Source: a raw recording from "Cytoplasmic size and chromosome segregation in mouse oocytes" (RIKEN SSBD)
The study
The authors halve or double the cytoplasm of mouse oocytes, film controls alongside, and test whether cytoplasmic size affects the acentrosomal spindle and the chromosomes in meiosis I.

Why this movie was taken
It is one of many raw recordings made to compare oocytes of different cytoplasmic size. Whether this oocyte was halved, doubled or a control was not recorded. Left panel: confocal fluorescence, a maximum projection of 11 planes 4 µm apart, so depth is lost. Green (EGFP) is probably spindle microtubules and magenta (mCherry) probably chromosomes; both are inferred, as the archive names no markers. Right panel: transmitted light, middle plane only. 0.119 µm per pixel, field 53 µm. 200 frames about 5.02 min apart, 0 to 1000 min; the stage at the first frame is not recorded. Nineteen frames are missing and black. Jumps of the whole field are probably the microscope re-centring on the chromosomes. Images are smoothed, gamma 0.8, with fixed contrast per channel, so a weak channel can show mostly background; bleaching is uncorrected. The recording was not chosen for what it shows and may be uneventful.

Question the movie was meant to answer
How do the spindle and chromosomes behave over time in this oocyte, for comparison with oocytes of other cytoplasmic sizes?

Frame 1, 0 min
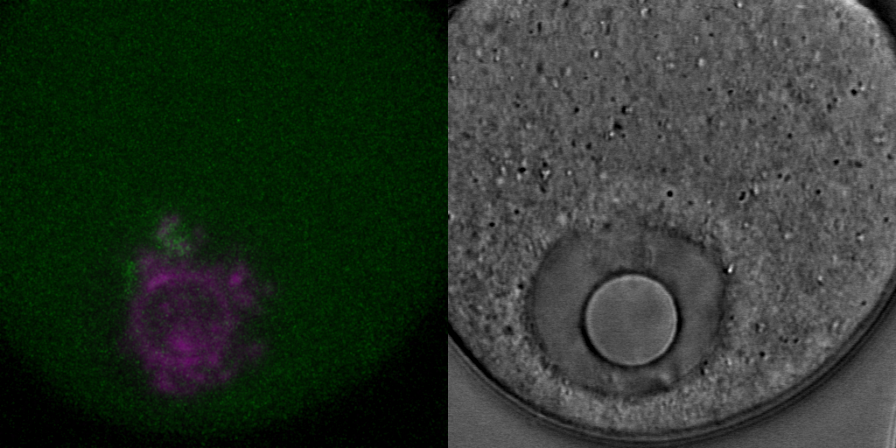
This is a mouse oocyte in prophase I, with its germinal vesicle (the large nucleus) intact; one frame cannot tell whether it is held in arrest or already released. Transmitted light shows a smooth nucleus about 22 µm across holding one round, compact nucleolus about 11 µm wide, set off-centre near the cortex in granular cytoplasm.

On release from arrest, CDK1 activity normally rises, the nuclear envelope breaks down and the chromosomes condense. With no centrosomes, many microtubule-organising centres (MTOCs) and chromatin-driven nucleation build a microtubule ball that becomes a bipolar spindle. Bivalents align, the spindle moves to the cortex, and homologues separate as a small polar body is extruded. The experiment asks whether cytoplasmic volume, by diluting or supplying shared factors, alters spindle assembly and chromosome alignment.

The presumed chromatin signal is confined mostly to the nucleus, with brighter patches around the nucleolus, so the chromosomes are not yet individual condensed bodies. The presumed microtubule marker is diffuse through the cytoplasm, apart from faint patches at the nuclear periphery that are probably MTOCs with short microtubules. There is no spindle. The visible curvature hints at a cell smaller than the usual 70–80 µm (PMC4728387), but the edge is cropped, so its size class remains open.

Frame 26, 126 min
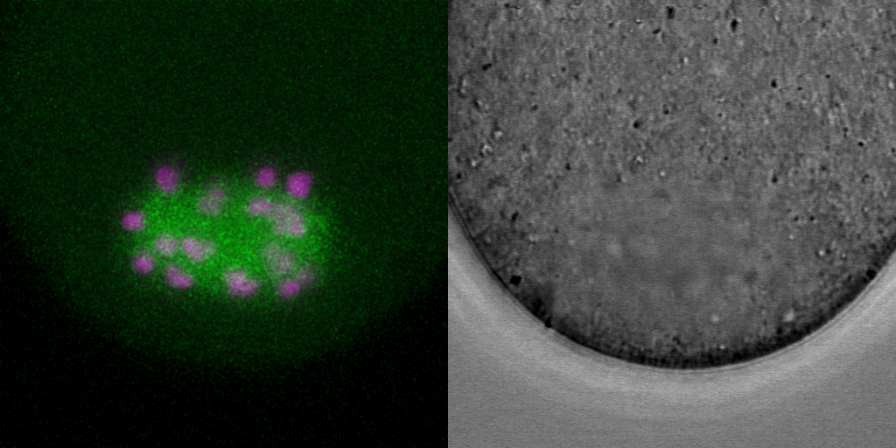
The oocyte has resumed meiosis and is now in early prometaphase I, building its spindle around chromosomes that are not yet aligned. By 20 min chromatin had condensed into strands around a shrinking nucleolus and the nuclear boundary was fading. By 25 min nucleus and nucleolus were gone from view and the chromatin had collapsed into bright clumps, as expected when rising CDK1 dismantles the envelope. Breakdown so soon means the oocyte was already leaving arrest at the first frame.

Presumed microtubules were sparse at 40 min, formed a compact ball about 15 µm across around the chromosomes at 50–65 min, and were a dense, elongated array by 85 min. That array then mainly broadened, to about 23 by 14 µm. Chromatin-driven nucleation and MTOCs probably fuel this. The array is elongated, but distinct poles are not evident. Separate chromosomes, probably bivalents, lie largely around its surface, perhaps pushed outward by microtubules. Organelle granules are sparse in the spindle region.

The cell outline grew pointed at breakdown, then rounded up. Once round, its visible arc fits a circle about 60 µm across, below the usual 70–80 µm (PMC4728387). Reduced cytoplasm would explain this, but the arc is partial and the projection covers only 40 µm of depth.

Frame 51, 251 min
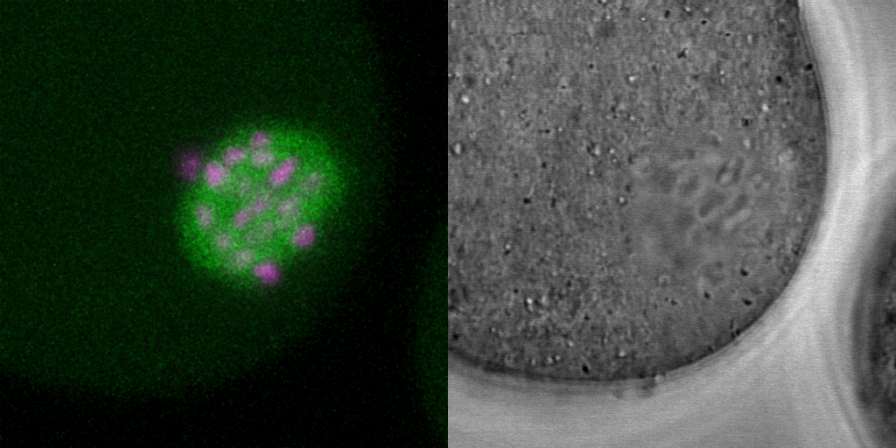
The oocyte has organised a bipolar prometaphase I spindle and drawn most bivalents toward its middle. The presumed microtubule array lengthened to about 28 µm by 166 min, as chromosomes cleared its ends and lay mainly along its flanks. By 191 min most formed a loose band across the long axis, consistent with kinetochores and plus-end motors moving bivalents toward the equator while MTOCs sort into two poles.

The array then turned and foreshortened to a nearly round profile about 20 µm across, with chromosomes spread over its face. This is probably a view close to pole-on, rather than collapse or lost alignment: many chromosomes now share the middle plane in transmitted light. Either the spindle tilted or the whole oocyte rolled, so apparent approach to the cortex is not proof of migration. At least one chromosome remains outside the array, suggesting incomplete alignment. Homologue separation and polar body extrusion have not appeared.

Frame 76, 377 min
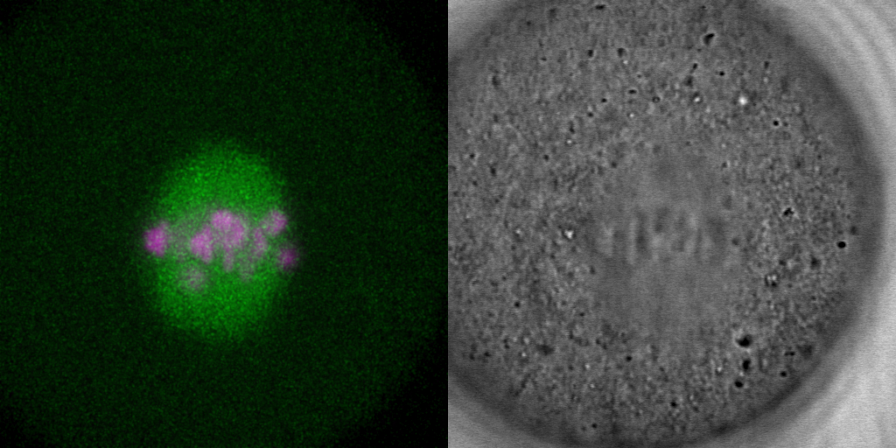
The oocyte is holding a bipolar spindle with bivalents gathered at its equator: late prometaphase or early metaphase I, with homologues still together. Within 20 min of the last near end-on view, the array appeared side-on at 291 min with a transverse chromosome band, which supports my pole-on reading and argues against collapse. The axis then swung by roughly a right angle, through spindle rotation, oocyte rolling or both.

The spindle has stayed a blunt barrel, about 24 by 17 µm, shorter than the 28 µm at 166 min; compaction or residual tilt could explain this. In transmitted light many bivalents stretch along the axis, probably under tension from bi-oriented kinetochores. Alignment is imperfect: at least one lies off the equator and others sit at the spindle's edges.

The spindle now appears well away from the visible cortex, but the blurred rim suggests an off-centre plane, so neither inward movement nor cell size can be read directly.

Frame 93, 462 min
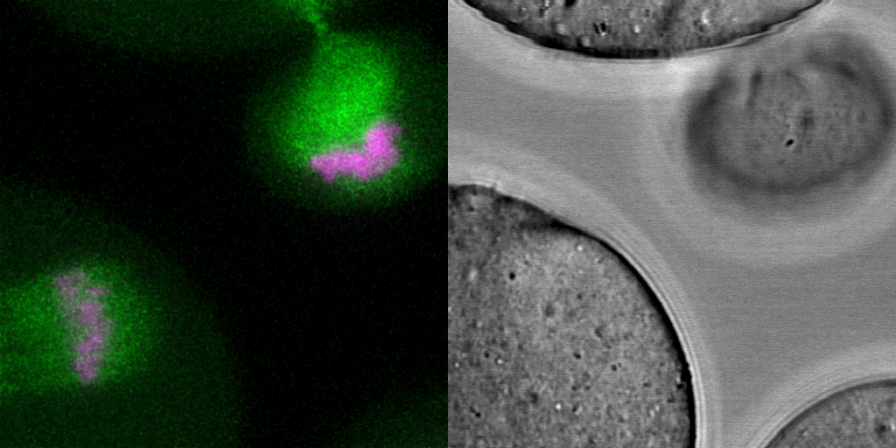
The oocyte has completed its congression to metaphase I and by 462 min has probably just entered anaphase I, while a neighbouring oocyte is already finishing its first division. The off-equator bivalent joins the band by 392 min, then edge stragglers are drawn in. By 447 min the bivalents lie side by side as rods along the spindle axis, as expected if bi-oriented kinetochores pull homologues that cohesin and chiasmata still hold together. The spindle keeps a similar barrel shape while its axis turns.

The full plate is still present at 457 min. Five minutes later the chromatin in view is a band about 5 instead of 8 µm thick, carries about half the signal, and lies roughly 17 instead of 25 µm from the cortex. This fits homologues that have just parted, the outer set leading toward the cortex while the inner set lies beyond the view. Defocus alone is less likely, because the neighbour's chromosomes hardly dim.

The view drifts from 442 min, probably because automatic tracking is caught by the neighbour's brighter chromosomes, but our oocyte stays in it throughout.

The small body, about 24 µm wide, is probably the neighbour's first polar body: chromosomes sit at its far side, and microtubules taper to a thread reaching the adjacent large cell, like a central spindle pinched into a midbody. Later frames may follow this neighbour, so its division must not be credited to our oocyte.

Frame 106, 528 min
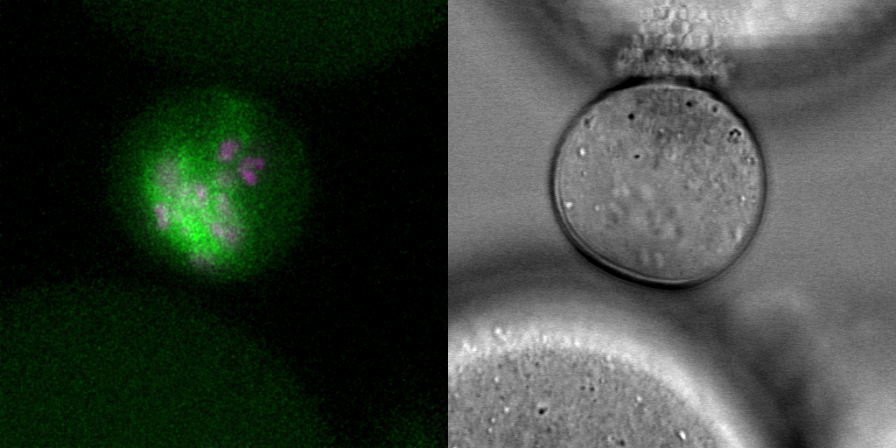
Our oocyte is carrying out anaphase I and extruding its first polar body, while the neighbour and its polar body rebuild microtubule arrays. The outer chromosome set, already separated at 462 min, lies about 7 µm from the cortex by 467 min and beyond the main cell's outline by 472 min, with a dense midzone trailing behind it. By 482 min that midzone narrows at a waist, as expected when a cytokinetic ring pinches off a first polar body; by 492 min a bright knot marks the waist, perhaps a forming midbody. The inner chromosome set is out of view, so equal segregation cannot be checked.

The neighbour's polar body now fills the view. Its compact chromosome set gained microtubules on both sides by 472 min, then loosened into separate bodies within an irregular array, several now lying outside it. Chromatin-driven assembly probably continues under recovering CDK1, without stable alignment.

At 508 min the neighbouring large cell holds its own scattered chromosomes in a rounded array, consistent with early meiosis II and supporting the polar-body reading. The large cell beneath the polar body at 528 min is probably our oocyte, which stays at the lower side of this polar body as the view moves.

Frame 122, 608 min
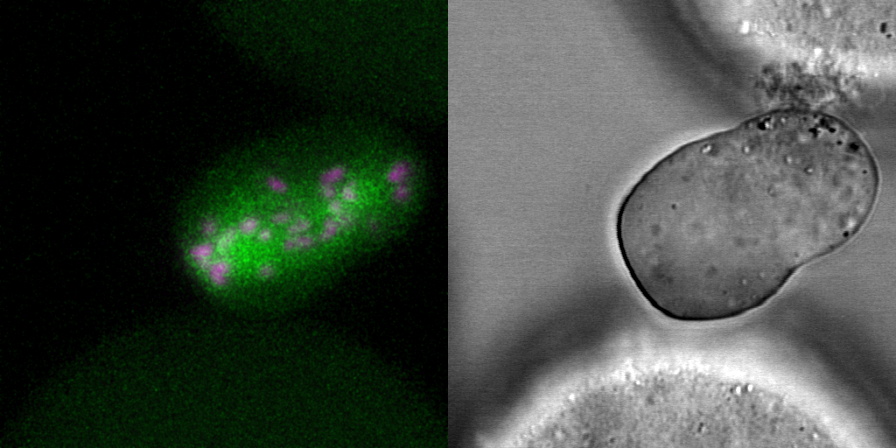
The neighbour's probable polar body is changing shape as a cell while its microtubule array stretches through it and fails to align its chromosomes. By 553 min the array has opened into a V, with chromosomes along both arms. From 583 min it is one long streak, and the body elongates along the same axis, from about 25 µm and nearly round to roughly 32 by 20 µm.

Shallow indentations face each other at 608 min, suggesting cortical actomyosin tightening around a waist, perhaps an attempted division. Microtubules pushing on a small, soft cortex could also produce the elongation. Chromosomes sit at both ends, but many remain strewn between them, so this is not orderly anaphase. Whether sister chromatids have separated cannot be resolved. The absence of a plate suggests weak bipolar attachment or control.

The large cell below is probably our original oocyte. A small body with chromosomes and dense microtubules sits at its side at 563–578 min and could be its first polar body. The oocyte's own meiosis can hardly be followed here, and the neighbour's behaviour says nothing directly about it.

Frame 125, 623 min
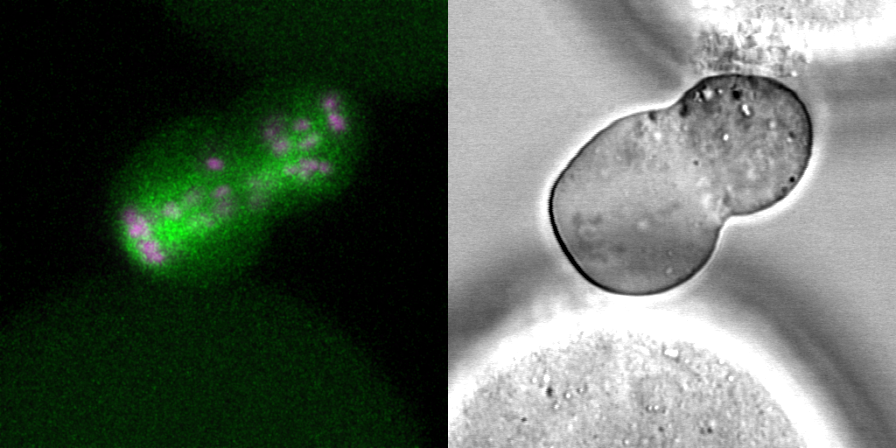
The neighbour's probable polar body is now cleaving, and its disordered chromosome array is being parted into two unequal compartments. The shallow indentations have become a sharp two-sided furrow: the waist narrows steadily from about 18 to 14 µm in 15 min, while the body lengthens to about 34 µm. Such local inward bending favours a contractile actomyosin ring and weakens my alternative of microtubules simply pushing the ends apart, though microtubules may still help stretch the cell.

The microtubule array thins where it crosses the waist but stays continuous, perhaps acting as a central spindle that positions the ring. Chromosomes previously strewn along the middle have mostly shifted into one lobe or the other by 623 min. This looks like a crude, anaphase-like separation without a preceding plate. One chromosome stays beside the array, in the larger lobe, probably poorly attached. Equal segregation therefore seems unlikely, and sister separation is still unresolved. The lobes remain joined by a broad neck, so cytokinesis is incomplete and could yet regress.

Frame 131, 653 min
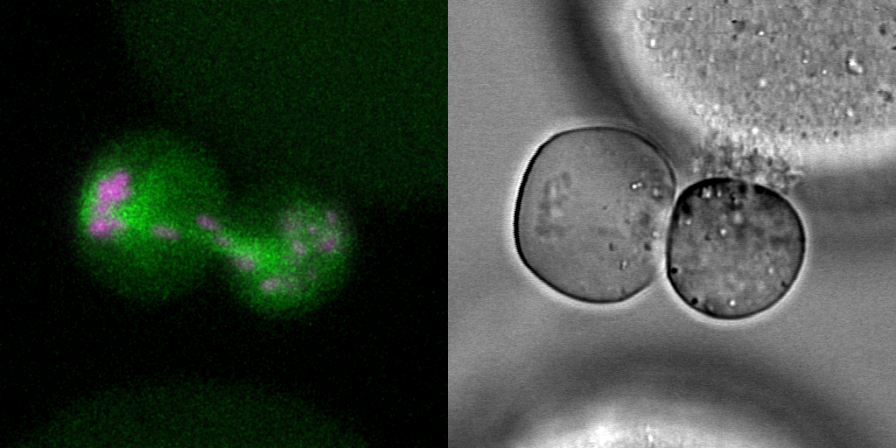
The neighbour's probable polar body has almost finished constricting into two unequal cells, but chromosomes remain caught in the bridge between them. The furrow deepens steadily and each lobe rounds up, to about 20 and 16 µm across. By 653 min a boundary runs along their contact and only a thin microtubule strand crosses it. This strengthens the contractile-ring reading and makes regression less likely, though not impossible.

In the larger cell, most chromosomes gather into a compact mass near the cortex opposite the furrow, while its microtubules become more diffuse. The smaller cell keeps its chromosomes scattered, with dense microtubules converging on the bridge. Several chromosomes trail along that strand, at least one at the boundary, probably laggards with poor or conflicting attachments. In somatic cells, trapped chromatin delays abscission through Aurora B; the same might happen here. The smaller cell is also more granular, suggesting unequal organelle inheritance. Complete separation is not shown.

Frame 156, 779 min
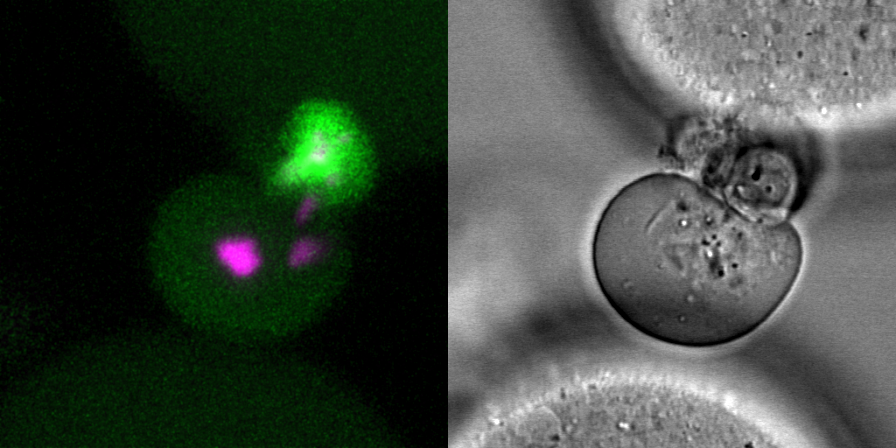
The neighbour's probable polar body first exited division unevenly, then partly undid its cleavage. In the larger compartment, chromosomes packed from a band into one bright mass by 739 min, while its microtubules and the bridge strand largely disappeared. This suggests falling CDK1 activity, although no nucleus has visibly re-formed. The smaller compartment kept a dense, curved array with scattered chromosomes, elongated and furrowed again from about 714 min.

By 759 min its lower lobe seems continuous with the larger cell; at 779 min one smooth outline, about 25 by 21 µm, encloses both the compact mass and a dimmer chromatin patch. Refusion through an unsevered bridge is likely, perhaps because trapped chromosomes blocked abscission. I was therefore wrong to call regression less likely at 653 min.

Around the patch, microtubules have vanished, probably through mixing with the exited cytoplasm. The other lobe is now a small body, roughly 10 µm across, with intense microtubule signal; shrinkage may be concentrating the marker. One chromosome lies between them.

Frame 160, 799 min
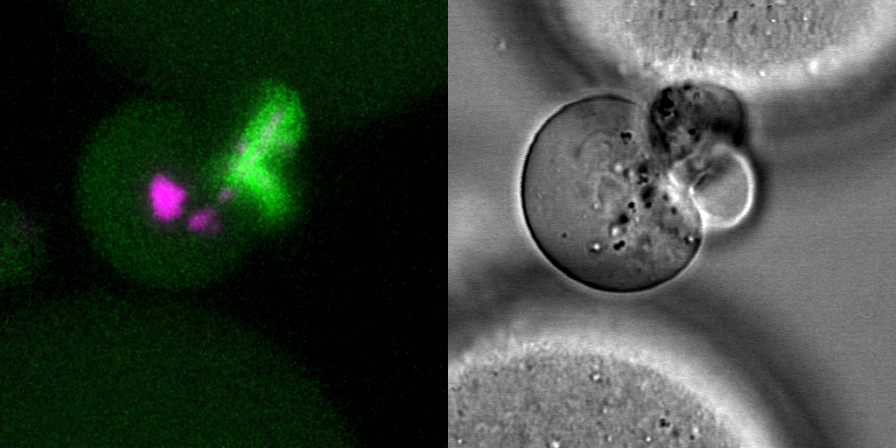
The neighbour's polar-body remnant is now two physiologically different parts. The small body keeps a dense microtubule array and resolves into two lobes, while the fused larger cell still shows no spindle. From 789 min its compact profile opens into a V, with most of its chromosomes strung along the arm in a dark, granular lobe. The other arm enters a clear lobe about 7.5 µm wide, with few granules and little chromatin. Cortical contraction probably squeezes cytosol into this bleb-like lobe; a renewed uneven cleavage or early degeneration could look similar. Together the lobes span about 17 µm, so the compact 779 min profile was partly overlap, weakening my shrinkage explanation.

In the larger cell, the dim chromatin patch moves from about 8 to 5 µm from the bright mass, mostly after 789 min. As the small body swings round at the same time, rolling may explain this better than transport. The chromosome between the bodies persists, suggesting the bridge is still unsevered.

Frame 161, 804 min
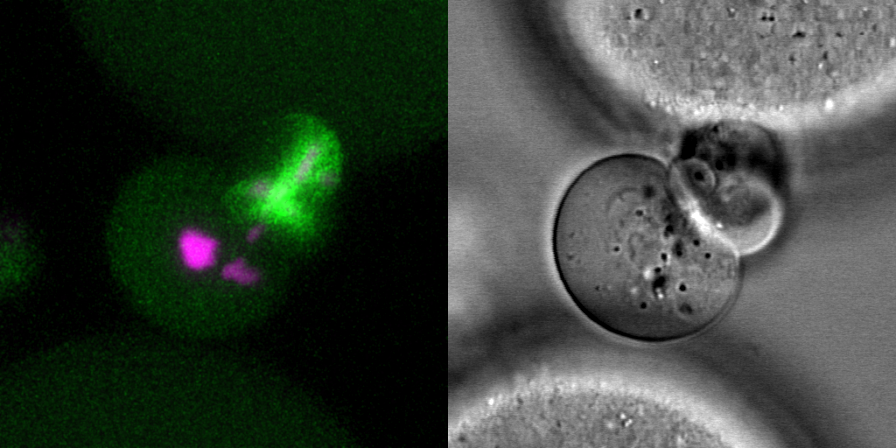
The neighbour's small polar-body remnant is now bulging in a second direction, while the fused larger cell remains without a spindle. Within 5 min a rounded lobe about 4 µm wide has appeared on the side facing the larger cell. It overlaps a faint extension of the microtubule marker, making the V three-armed, and a chromosome that lay along the array's flank now sits in it. Multiple, rapidly arising lobes fit cortical blebbing, in which actomyosin pressure pushes cytosol through weak cortex, better than the renewed cleavage I considered; early degeneration remains possible. Microtubules may be pushing outward too, or simply being carried along.

In the larger cell the dim chromatin patch stays about 5–6 µm from the bright mass. The earlier approach has not continued, which fits rolling rather than directed transport. The intermediate chromosome persists between array and patch. A sharper, curved interface separates the bodies in this middle plane, but a bridge elsewhere could still connect them.

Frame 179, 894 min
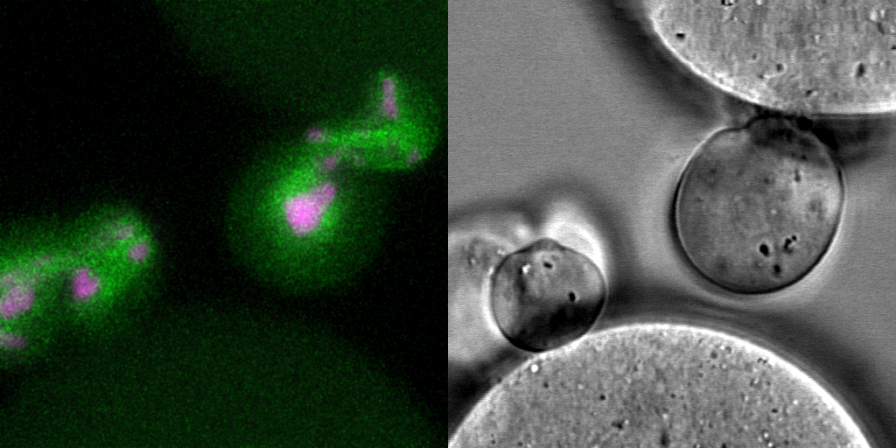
The fused larger cell regains microtubules around its compact chromosomes, so its loss of a spindle was not permanent. The dim chromatin patch reaches the bright mass by 834 min and stays joined as a short tail, before microtubules show there. This weakens my view that their approach was only rolling.

The small body's array meanwhile stretches into a bent ribbon toward the larger cell. By 864 min a dense microtubule patch with small chromosomes abuts the mass on that side; by 879–894 min a graded halo surrounds it. The broken interface gives way to one smooth outline about 20 µm across, while the small body lies mostly outside this plane. Microtubules starting on the bridge side suggest that M-phase cytoplasm, with high CDK1, leaked through a reopened bridge and let chromatin nucleate microtubules again. CDK1 recovering within the larger cell is possible, and overlap in the projection may explain part of the patch. No bipolar spindle is visible.

Another small cell group nearby also holds scattered chromosomes in an irregular array; its parentage is unknown.

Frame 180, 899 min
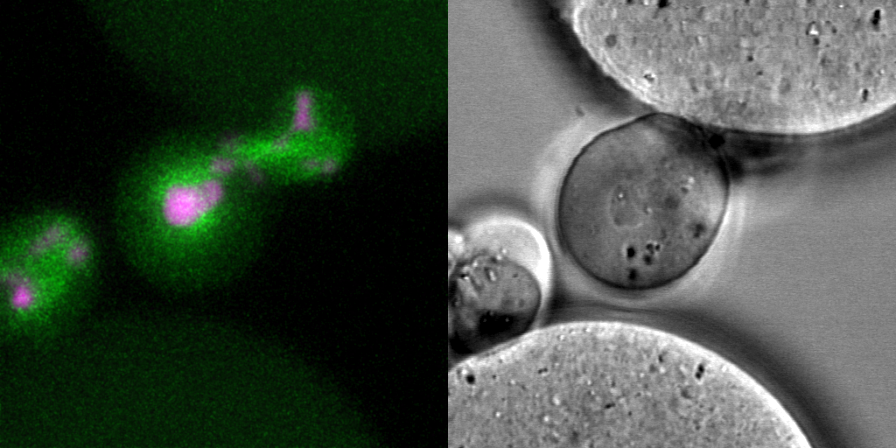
The fused larger polar-body cell has mostly rolled as a unit, with no new step in spindle assembly. In 5 min it shifts about 6 µm relative to the lower oocyte, toward the other small cell group. Its dark granules, compact chromosome mass and dimmer chromatin tail turn the same way, by roughly 10–20°. That shared turn points to passive movement along the neighbouring oocyte rather than chromosome transport.

The microtubule halo persists around the mass, so its regrowth is not a one-frame flicker, but it has not sharpened into two poles. This fits local, chromatin-driven nucleation without pole organisation. The small body's ribbon still reaches toward the halo, with small chromosomes in the gap. Their persistence fits an unsevered bridge, though overlap in depth remains possible.

Transmitted light shows an oval outline, about 4 µm wide, where the compact mass lies. Fainter outlines coincided with the mass at 739 and 799–824 min, so this is not clearly a new structure. It is probably the dense chromatin lying in the middle plane; a re-formed nuclear envelope cannot be excluded.

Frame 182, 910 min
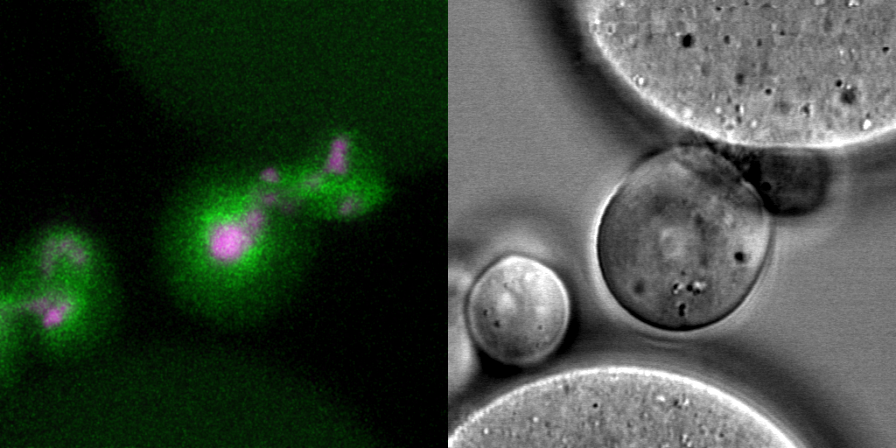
The fused polar-body cell still has not turned its microtubule regrowth into a spindle. A broad halo persists around one compact chromosome mass, with the dimmer tail still attached and slightly slimmer. Chromatin seems able to sustain microtubules locally, but poles are not being sorted.

In the small body, chromosomes keep their spread-out arrangement while the ribbon looks broader and fainter, through depolymerisation or marker bleaching. Small chromosomes still occupy the gap, fitting a persistent bridge without proving it. The small body now shows as a dark, granular profile about 8 µm wide pressed against the larger cell.

The optical plane has shifted, so the nearby group's switch from a dark granular cell with a clear cap to one clear, 12 µm cell is not fusion; its chromosomes change little. The oval outline over the compact mass becomes a smaller bright patch. This gives no sign of a swelling nucleus, favouring dense chromatin over a re-formed envelope, though the focus change makes this weak evidence.

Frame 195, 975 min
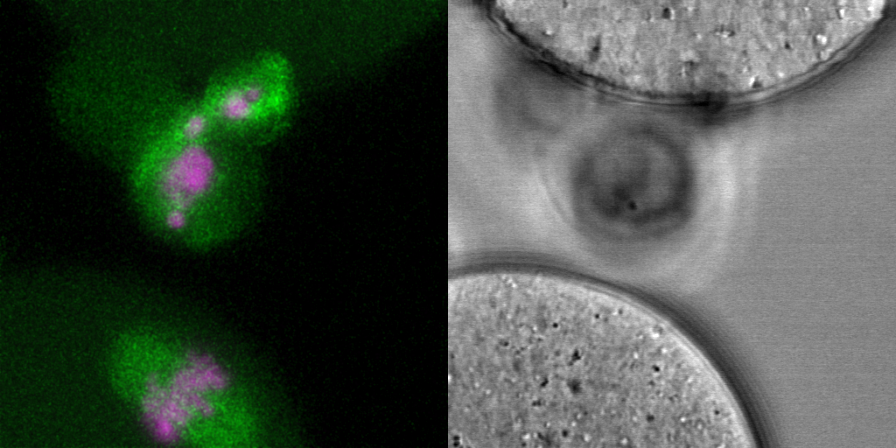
The fused polar-body cell still fails to make a bipolar spindle, whereas the oocyte below it, whose chromosomes come into view by 955 min, has a far more ordered one. In the polar-body cell the compact mass opens into a triangular shape by 920–925 min, and from 945 min a chromatin satellite lies about 5 µm away on the side opposite the small body, usually joined by a thin strand. The mass also broadens and dims; loosening by renewed M-phase forces is possible, but rolling and departure from the imaged depth could explain much of this, including apparent shrinkage. The even halo weakens, leaving microtubules strongest along one flank, continuous with the small body. There, chromosomes gather centrally beneath a rim of microtubules. Chromatin still lies between the bodies, consistent with an unsevered bridge.

By 975 min, the oocyte's chromosomes form an uneven band, roughly 12 µm wide, across its elongated microtubule array. Their total signal is about 0.6 of our oocyte's metaphase I set, nearer the half set expected in meiosis II, though bleaching and depth affect it. Alignment is incomplete or tilted in projection. This is probably our original oocyte, which lay below the polar body earlier, but tracking is broken. Its cytoplasm probably supports pole organisation and attachment that the polar body lacks.

